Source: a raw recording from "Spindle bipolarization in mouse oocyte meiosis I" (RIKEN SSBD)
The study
Oocytes build their spindle without centrosomes, so two poles must arise without predefined cues. The authors ask which structures and factors contribute to this in mouse oocytes, including kinetochores, the kinetochore complex Ndc80 and Prc1, a crosslinker of antiparallel microtubules.

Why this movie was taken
It is one of a collection of live recordings comparing oocytes after Prc1 RNAi with others, including Ndc80f/f oocytes with no RNAi named. This is a single Ndc80f/f (floxed Ndc80) oocyte after Prc1 RNAi; the record mentions no deletion of Ndc80. Left panel: confocal fluorescence, EGFP-Map4 (microtubules, green) and H2B-mCherry (chromosomes, magenta), a maximum projection of 11 planes 4 µm apart, so depth is lost. Right panel: transmitted light, middle plane only. 0.119 µm per pixel, field 53 µm. 238 frames about 4.99 min apart, 0 to 1183 min; the stage at time 0 is not recorded. Jumps of the whole field are probably the microscope re-centring. Smoothed, gamma 0.8, fixed contrast for this movie alone; bleaching uncorrected. 39 frames are missing and black. It was not chosen for what it shows and may be uneventful.

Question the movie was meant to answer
With Prc1 targeted by RNAi, how do the microtubules and chromosomes become organised over time, and does the spindle's shape and polarity differ from that in oocytes without this RNAi?

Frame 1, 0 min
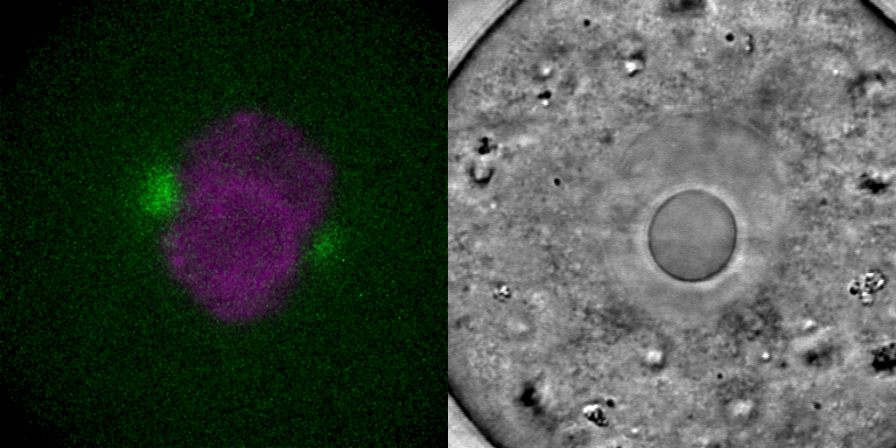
This fully grown mouse oocyte is still in meiotic prophase I, with its chromosomes enclosed in the germinal vesicle, the large oocyte nucleus. H2B-mCherry fills that nucleus diffusely, about 25 µm long, instead of marking separate chromosomes, and transmitted light shows a single round, smooth nucleolus of about 10 µm. Together these argue that the envelope is intact and that much of the H2B is free in the nucleoplasm.

Mouse oocytes lack centrioles and build their spindle from acentriolar microtubule-organizing centres (MTOCs). EGFP-Map4 marks two unequal microtubule foci on opposite sides of the nucleus, probably MTOCs, over a weak cytoplasmic haze. The nucleus is indented beside both foci, so microtubule forces may be deforming the envelope; the projection cannot prove contact. Two foci now do not predefine two poles.

In other work, envelope breakdown lets MTOCs fragment and microtubules gather around the chromosomes as a ball, which elongates as motors and crosslinkers sort antiparallel microtubules and push MTOCs to two ends. Prc1 bundles such overlaps, and in mouse oocytes Ndc80 helps recruit it to kinetochores. With Prc1 targeted by RNAi, the test is whether this ball still becomes a stable, two-poled spindle. No spindle exists yet, so any defect remains unseen.

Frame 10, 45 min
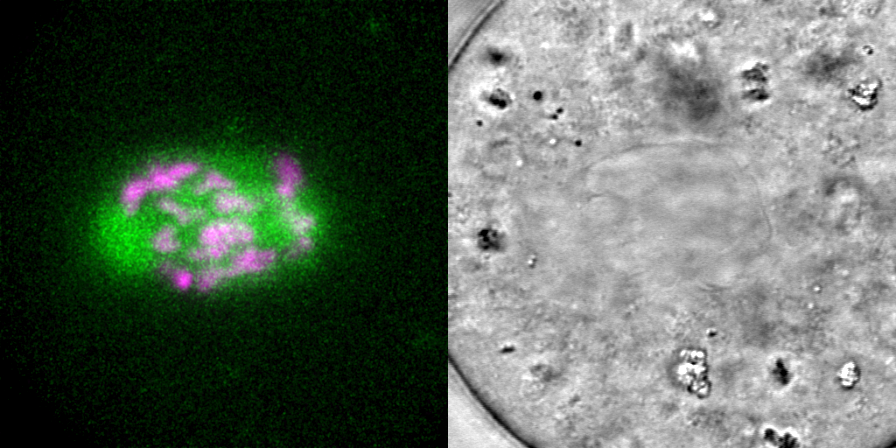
The oocyte has resumed meiosis, losing its germinal vesicle and starting to build a spindle. By 10-15 min the diffuse H2B has given way to textured, then separate chromatin, and the nucleolus shrinks to about 8 µm before nearly vanishing at 20 min. This places envelope breakdown at roughly 10-20 min, probably driven by rising Cdk1 activity, which also condenses the chromosomes.

The chromosomes first draw together, then spread apart as microtubules fill the space among them between 30 and 45 min. Map4 brightens strongly at fixed contrast, so microtubule mass is growing, probably through RanGTP-dependent nucleation near chromosomes as well as from the MTOCs. Several chromosomes now lie along the edge of the mass, perhaps pushed outward.

The mass is already oval, about 27 by 16 µm, extended between the two original foci, the larger of which stays compact. That gives it an early axis, but no focused poles or metaphase plate. Prc1 RNAi has not blocked assembly; its effect on bipolarity remains open.

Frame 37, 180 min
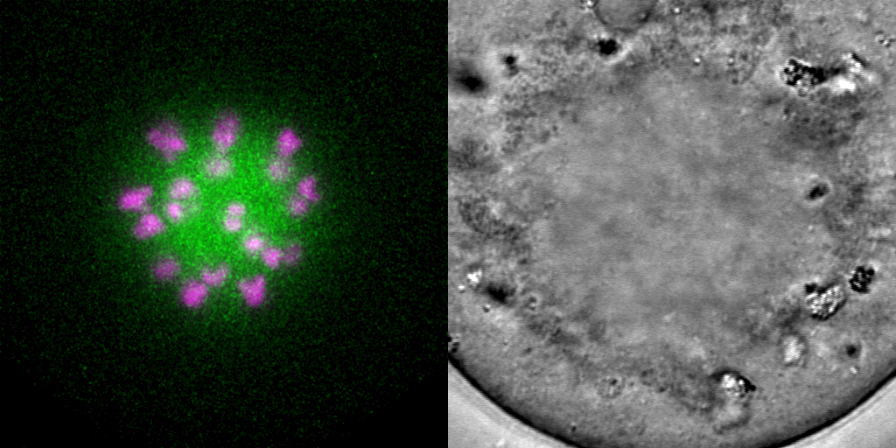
The oocyte has lost its early spindle axis and now holds a rounded microtubule ball with individual chromosomes spread around it. The oval mass still leans along a diagonal at 70 min, but by 90 min it is nearly round and both original Map4 foci have merged into a diffuse signal, probably because the MTOCs fragmented and dispersed. The axis I noted at 45 min was therefore transient.

Condensation has resolved the chromatin into compact bodies, many two-lobed, as expected for bivalents. Most lie at the rim, about 24 µm across, probably carried outward by polar ejection forces. From 90 to 180 min they shift only locally, without forming a plate.

In other work, mouse oocytes pass through such a ball for hours, so this is not yet a Prc1 defect. The projection also can't exclude a chromosome belt viewed down a spindle axis. Organelles increasingly border a cleared zone around the ball.

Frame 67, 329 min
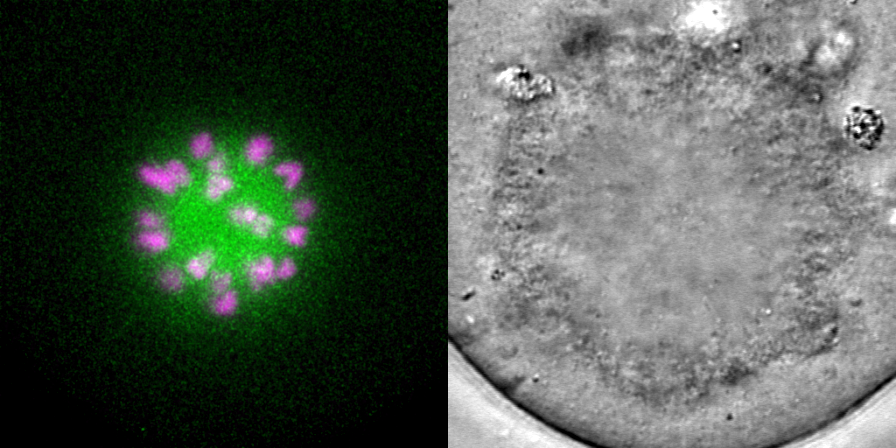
The oocyte still has a rounded microtubule ball with no distinguishable poles, now just over five hours after envelope breakdown. The ball has compacted slightly: the outer chromosomes span about 21-22 µm, down from roughly 24 µm, and Map4 is brighter in the middle. Microtubules have probably become denser, although continued EGFP-Map4 expression or a change in depth could contribute.

The bivalents keep shifting and turning locally, including those over the centre, without gathering into a plate in this view. Several show two lobes side by side, some pointing outward, which argues against all being stretched along the viewing axis, but an end-on belt remains possible.

At the same age, the companion oocyte filmed without Prc1 RNAi has a spindle about 1.7 times as long as wide, having elongated from about four hours after breakdown; this one is still round in projection (ratio about 1.0). Persistent roundness therefore fits weakened antiparallel crosslinking after Prc1 RNAi, but with one oocyte of each kind and no side view it remains provisional. Organelles now form a more continuous ring around the cleared zone, probably through motor-driven transport and actin.

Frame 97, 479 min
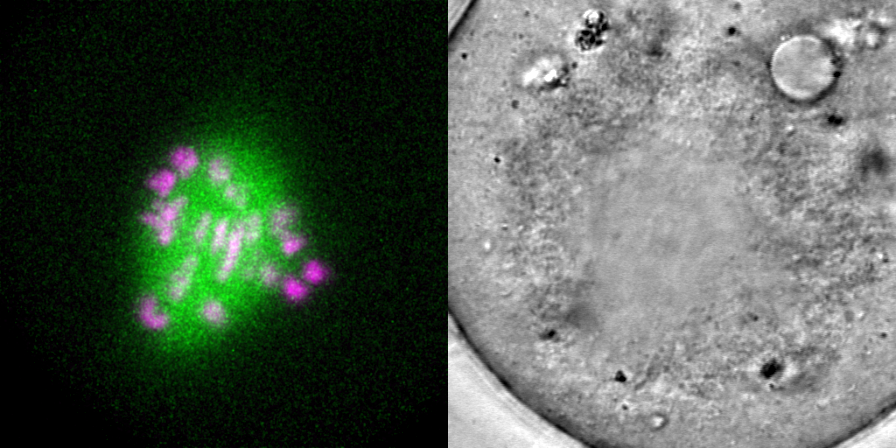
The oocyte is now pulling many of its bivalents in opposite directions along a shared axis, the first strong sign of a bipolar spindle in this view. The bivalents vacate the middle to form a ring by 404 min; by 429 min several are stretched, and at 479 min a central group lies nearly parallel, the longest about 6 µm. Map4 lengthens along that same axis from round at 409 min to about 1.4 times as long as wide from 449 min, roughly 27 µm, but its ends stay broad.

Stretching probably reflects sister kinetochore pairs of each bivalent attaching to opposite poles while chiasmata resist the pull. Other bivalents remain compact, at the flanks or near one end, so alignment is incomplete.

The axis appears about seven hours after envelope breakdown, against roughly four in the companion oocyte without Prc1 RNAi, so bipolarization looks delayed. The ring could still be an end-on spindle that then tilted into view. But in other work chromosomes form a prometaphase belt on the still-spherical spindle before it elongates (PMC12457643), and the companion shows such a belt about 40 min before elongating, so the ring may be that belt seen face-on. The organelle-free zone has narrowed around the spindle.

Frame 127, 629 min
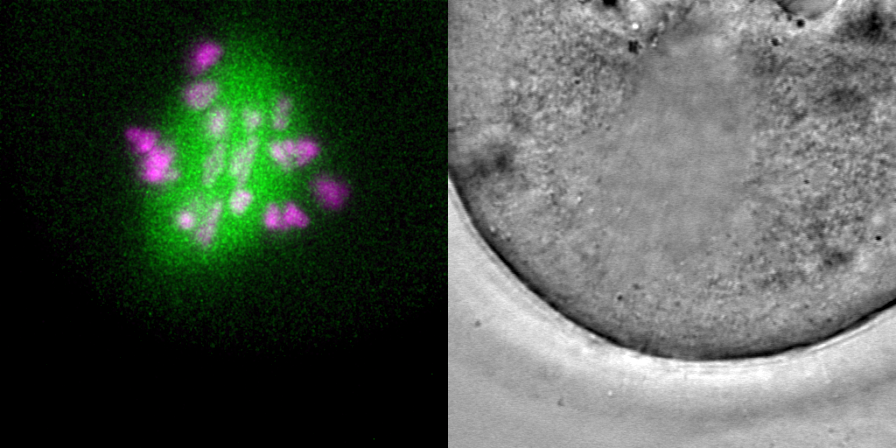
The oocyte keeps a bipolar axis but does not hold its chromosomes at the equator. Parallel, stretched bivalents gather into a broad central band by 504-529 min, a partial congression; after 554 min the band loosens, with some bivalents lying one beyond another along the axis at 579 min and one reaching past a spindle end at 594-604 min. By 629 min the chromosomes span about 23 µm along the axis, two of them lying toward one end. Others sit in compact groups at the flanks, outside the dense Map4.

The continued stretching suggests that many bivalents are still pulled toward opposite poles. The dispersal probably reflects unstable attachments or unequal forces, perhaps because Prc1-dependent antiparallel bridges are weakened. About a fifth of the chromatin area lies outside dense Map4 here, against a few percent at most in the companion oocyte without Prc1 RNAi once its plate has formed. Tilt could exaggerate the scatter along the axis.

The Map4 ends remain broad and its length changes little, while the organelle-free zone becomes longer and narrower. The spindle also shifts off-centre, to nearly 12 µm from the fitted oocyte centre against about 7 µm at 404 min, so relocation has probably begun. No anaphase is visible about ten hours after envelope breakdown; misaligned bivalents may be sustaining checkpoint signalling. The persistent axis supports true bipolarity.

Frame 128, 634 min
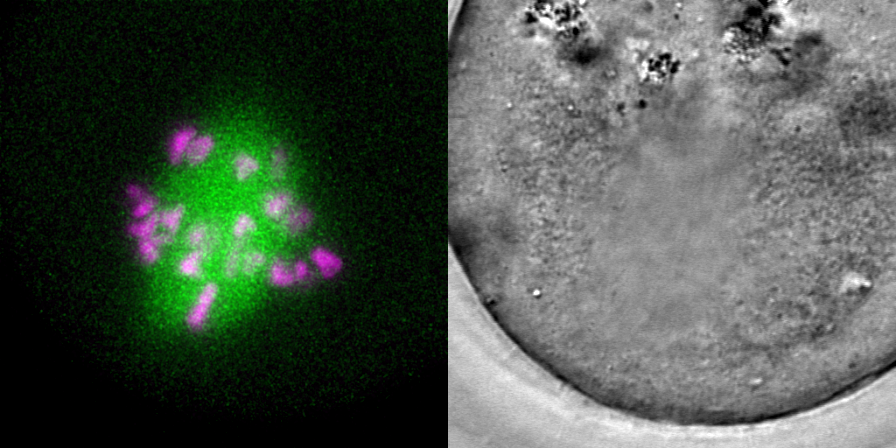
The oocyte keeps its bipolar axis, but its bivalents still trade places along it instead of settling at the equator. Relative to neighbouring chromosomes (the whole field was re-centred), the outermost bivalent at one end comes back by roughly 2-3 µm and now lies beside its former inner neighbour, while a rod-shaped bivalent about 5 µm long now sits nearer the opposite end. The chromosomes therefore still span about 24 µm. Opposite moves at the two ends suggest changing attachments or pulling forces, not a segregation wave, and no anaphase is visible.

The long parallel bivalents in the middle are no longer distinct, leaving a chromosome-poor patch of Map4. They may have lost tension or turned, but the focal depth probably changed with the re-centring, so some of this could be reorientation or sampling. Map4 keeps its broad ends and similar length. This supports unstable alignment on a persistent axis, though five minutes of movement cannot tie it to Prc1 loss.

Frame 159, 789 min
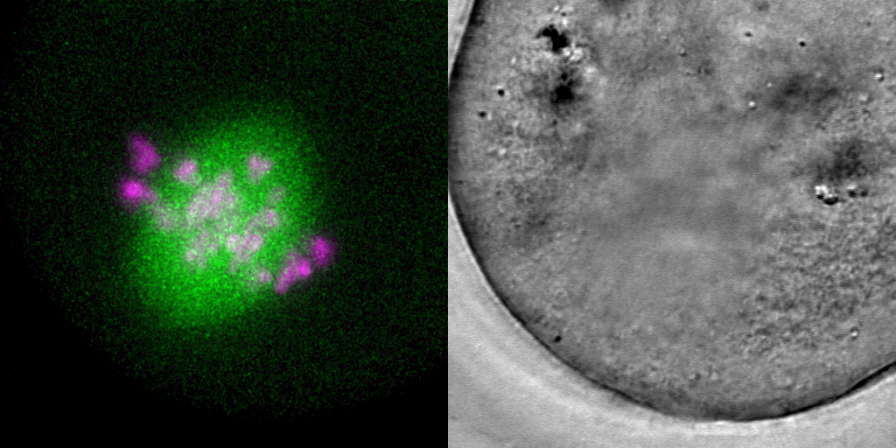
The oocyte regains a loose equatorial band of bivalents on its persistent bipolar axis, but still cannot hold every bivalent in it. At 649 min one bivalent lies past the dense Map4 at a spindle end and the chromosomes span about 27 µm along the axis; by 674 min it has probably been drawn back. By 659 min long, parallel bivalents of about 6-7 µm again cross the middle, so their disappearance at 634 min was probably brief reorientation or sampling, not lasting loss of tension. They persist through 764 min, while a bivalent again lies well toward one end at 739-764 min. None does at 789 min: the axial span is down to roughly 16 µm, although many bivalents look shorter, so tilt may contribute.

Across the axis the band remains about 27 µm wide, with compact bivalents at both flanks, outside the dense Map4. These may lack stable attachments to both poles. Map4 still has broad ends and looks rounder at 789 min. With no anaphase almost 13 hours after envelope breakdown, checkpoint arrest is plausible; weakened Prc1-dependent bridging could underlie the poor alignment.

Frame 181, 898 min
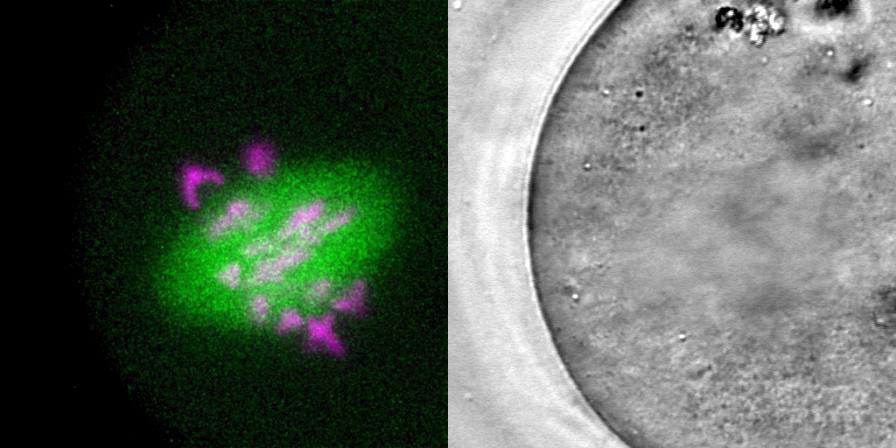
The oocyte again pulls its central bivalents hard along a bipolar axis, but still leaves others outside the spindle. At 824 min one bivalent lies near a spindle end; by 864 min none does, and a bundle of long, parallel bivalents, roughly 6-8 µm each, crosses the middle and remains to 898 min. Map4 is clearly oval again, about 30 by 17 µm with broad ends, so the rounder shape at 789 min was probably tilt or brief.

The axis turns about 35° in view, mostly between 798 and 863 min, but the surrounding cytoplasm turns by about the same angle, so the oocyte probably rolled with its spindle inside. The spindle has not moved nearer the cortex.

Bivalents at both flanks, beyond dense Map4, now show open V or cross shapes, so chiasmata probably still join homologues not under bipolar tension. Roughly 14.7 hours after envelope breakdown there is still no anaphase. This fits sustained checkpoint signalling, while its link to Prc1 remains unproven from one oocyte.

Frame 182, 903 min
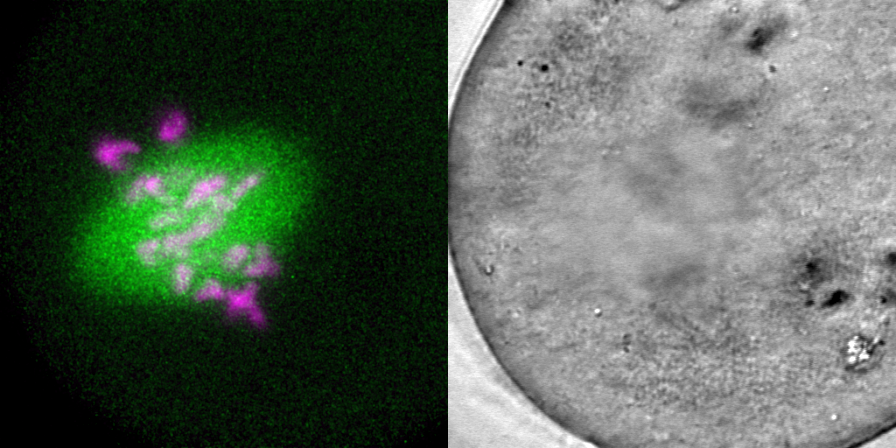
The oocyte holds the same arrangement over these five minutes: a broad-ended bipolar spindle with long, parallel bivalents across its middle and others stranded at both flanks. The chromosomes, spindle and nearby cytoplasmic inclusions shift by about the same amount, as expected from re-centring, so this is not spindle migration toward the cortex.

Relative to their neighbours, bivalents move by only about 1 µm. The V-shaped bivalent beyond the Map4-dense region looks more closed, while the cross-shaped one at the opposite flank keeps its form. The first has probably turned, since its homologues have not separated. The central bivalents remain roughly 6-8 µm long, although overlap could make some look longer, so opposing pulls probably persist.

Stable central stretching alongside unincorporated bivalents still fits a checkpoint-arrested meiosis I, with no anaphase visible. It adds no new evidence on whether Prc1 loss causes the misalignment.

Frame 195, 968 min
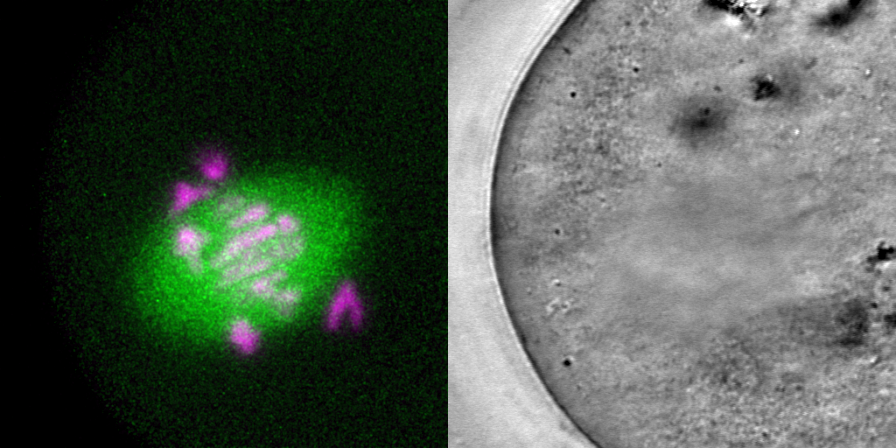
The oocyte keeps its central bivalents under opposing pull, while bivalents outside the spindle slide along it. By 913-923 min two bivalents drift toward one spindle end, and by 948 min they are no longer distinct there, probably having returned to the band. This excursion shows that the spindle can recover some misplaced bivalents.

At one flank, two bivalents that lay together at 948 min part by 958 min, and their gap widens from about 7 to 12 µm by 968 min. The one moving toward a spindle end travels parallel to the spindle axis, staying about 10 µm from it while advancing roughly 4 µm in 10 min. It is now an isolated open V, about 2 µm beyond the edge of dense Map4, with its arms joined at the apex, so a chiasma probably still links the homologues. A path along the spindle's surface suggests lateral, one-sided transport on sparse outer microtubules better than loss into the cytoplasm, though no such microtubules are resolved.

Long parallel bivalents still cross the middle, and the spindle's distance from the nearest cortex is little changed. With no anaphase about 16 hours after envelope breakdown, bivalents without two-sided attachment could still sustain checkpoint signalling. Poor retention at the equator fits weak antiparallel support, but its link to Prc1 remains unproven.

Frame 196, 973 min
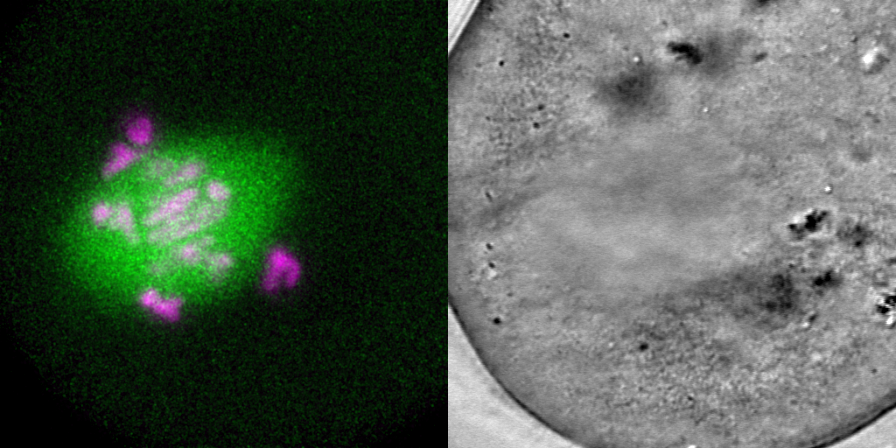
The oocyte keeps its bipolar tug on the central bivalents, while those at its margins turn and shift on their own. Chromosomes, spindle and cytoplasmic inclusions move together by about 9 µm, as expected from re-centring, so the spindle has not migrated. Against that shift, the long parallel bivalents barely change, which argues that their attachments to opposite poles are holding.

On the side of the band facing one spindle end, a chromatin body that overlapped its neighbour now lies beside it, about 2 µm further toward that end. These could be two bivalents sliding apart or one reorienting; the projection cannot tell.

The isolated bivalent has nearly stopped, moving only about 1 µm further toward its spindle end along the outside of the spindle. Its open V is now a shorter, closed arch, so it has probably turned with its homologues still joined. The flank bivalent it left has changed from a compact body to a two-lobed one, which also suggests rotation without stable tension. No anaphase is visible, and the scattered bivalents still fit checkpoint arrest.

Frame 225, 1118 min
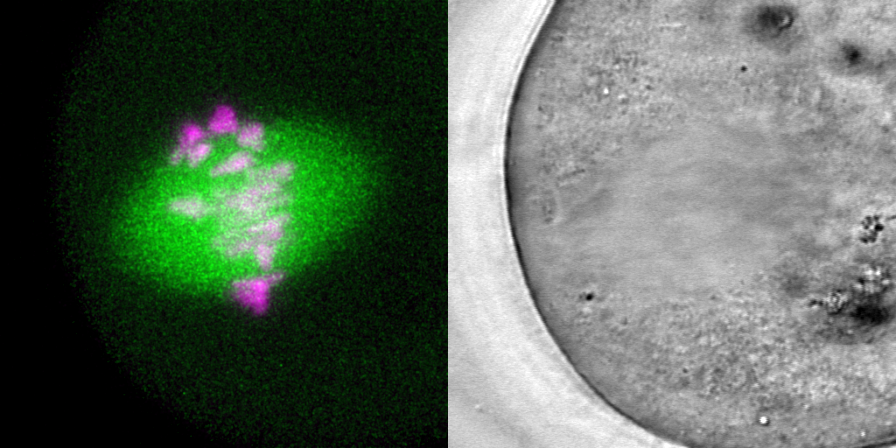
The oocyte recovers some of its stray bivalents while others are still pulled off the plate, so alignment stays dynamic and incomplete. The isolated bivalent reverses after 978 min and slides back along the outside of the spindle, rejoining the other flank bivalent by 993-998 min, about as fast as it left. Its excursion was therefore reversible, probably through renewed microtubule contact.

Toward one spindle end, a bivalent lies about 7 µm from the middle of the band at 1068 min and about 11 µm at 1093 min, then turns back and rejoins the band by about 1108-1113 min. On the opposite side, a chromatin body trails a thin strand toward the band at 1093 min and remains displaced. It may be a bivalent under strong, unequal pull.

Parallel stretched bivalents still cross the middle, with compact ones gathered at both flanks. Map4 is slightly longer, about 32 µm, but its ends remain broad. Such returns show that attachments can re-form, and weak stabilization fits, though does not prove, a Prc1 effect. No anaphase is visible after about 18 hours.

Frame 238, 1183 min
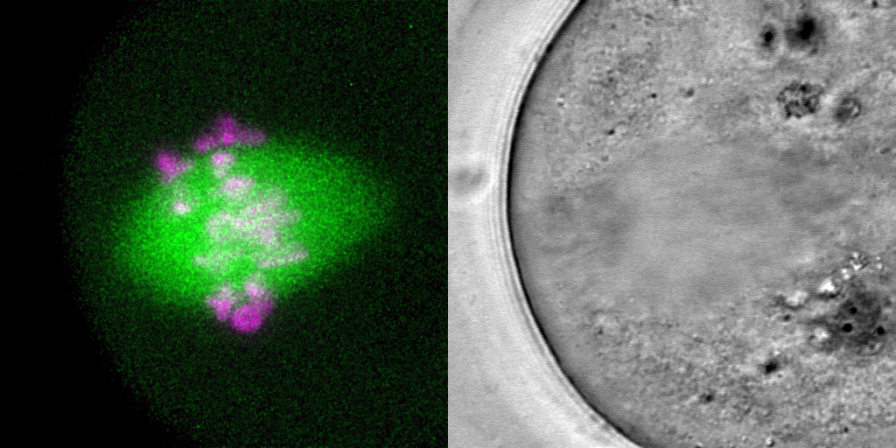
The oocyte ends the recording with a bipolar spindle that still pulls on its central bivalents but can't hold all of them at the equator. The body displaced toward one spindle end reaches back to the band as a strand at 1128 min and merges with it by 1163 min, so it was probably drawn back, like earlier strays.

One flank loosens meanwhile. Its cluster separates by 1163 min into an outermost three-armed body, which widens from about 6 to 8 µm by 1183 min, and two bodies on the side facing one spindle end. The arms remain joined, so this is probably an opening or turning bivalent, not segregation. Chromosomes at the opposite flank reshuffle but stay outside dense Map4.

Map4 remains about 32 µm long, one end tapering more than the other. About 19.5 hours after envelope breakdown, no anaphase or polar body is visible. The companion oocyte without Prc1 RNAi aligned its bivalents, entered anaphase about 15 hours after breakdown and extruded a polar body. After Prc1 RNAi, bipolarity was therefore possible, but stable alignment was not seen and checkpoint arrest is plausible; one oocyte of each kind cannot establish Prc1 loss as the cause.

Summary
This mouse oocyte builds a meiosis I spindle without centrosomes, from MTOCs and microtubules growing around chromosomes. The germinal vesicle is intact at 0 min, with two unequal Map4 foci beside it, and breaks down at about 10-20 min. By 45 min microtubules form an oval mass between the foci, but by 90 min this axis is lost and the foci are no longer distinct. A rounded ball with scattered bivalents persists to about 409 min, with a chromosome ring, probably a prometaphase belt, at 404 min. Bivalents then stretch in parallel by 429-479 min, probably because chiasmata resist pulling toward opposite poles, while Map4 elongates. A bipolar axis persists to 1183 min, about 19.5 hours after breakdown, and Map4 lengthens to about 32 µm. Alignment does not stabilize: bivalents stray toward the ends or sit at the flanks, and some return. No anaphase or polar body is visible. Bivalents without two-sided attachment may sustain checkpoint arrest, although imaging damage could also contribute, since DNA damage alone can trigger this checkpoint in meiosis I (PMC5665484).

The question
The movie shows microtubules becoming organised from foci (0 min) through a ball (329 min) to a spindle with opposed pulling (479 min onward), so bipolarity was possible after Prc1 RNAi. Compared with the one companion Ndc80f/f oocyte without this RNAi, it differs in three ways. Its axis appears later, about seven hours after breakdown against roughly four. Its spindle is stubbier, about 1.4-1.5 times as long as wide against about 1.8 when the companion's plate has formed. Its chromosomes are less confined: they typically span 17-19 µm along the axis against about 12, and about a fifth of the chromatin area lies outside dense Map4 against at most a few percent. The companion enters anaphase about 15 hours after breakdown and extrudes a polar body; this oocyte does neither in 19.5 hours. That fits published work placing Prc1 downstream of Ndc80 in timely bipolarization (PMC12214816). The comparison is one oocyte against one, in projection, with Prc1 depletion not measured, and tilt could distort lengths and the apparent onset, so it supports a Prc1 effect without proving it.

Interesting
1. Bivalents stray and return while central ones remain stretched. One slides along the outside of the spindle toward an end from 953 to 978 min, keeping about 10 µm from the axis, then returns by 998 min. I am confident of the path, less that it is one-sided microtubule transport. Dense 3D kinetochore tracking and cold-stable fibre assays, with Prc1 rescue, would test this.

2. Compact flank bivalents outside dense Map4 coexist with stretched central ones. Oocytes with half the dose of the sliding motor Kif11 show a similar split, stretching inner but not outer bivalents, with anaphase delayed or blocked (PMC12457643), and Prc1 is thought to promote Kif11-driven bipolarization (PMC12214816). Partial loss of antiparallel sliding could thus explain both features here; confidence is high for the arrangement, moderate for the parallel and low for the arrest. Several tensionless kinetochores are thought to be needed to block anaphase in oocytes (PMC3898714). Inter-kinetochore distances by position, Mad2 imaging and Mps1 inhibition would test this.

3. The spindle moves off-centre as it becomes bipolar, from about 7 µm from the fitted oocyte centre at 404 min to nearly 12 µm by 629 min, then stays at about 11-14 µm to the end. In the companion it moves similarly during elongation, to about 14 µm by 309 min, but then on to about 20 µm by 584 min. Relocation may therefore start normally and stall. Confidence is moderate for the plateau and low for the cause, because the fit uses part of the cell edge in one plane. Whole-oocyte imaging with actin or formin-2 perturbation would test it.

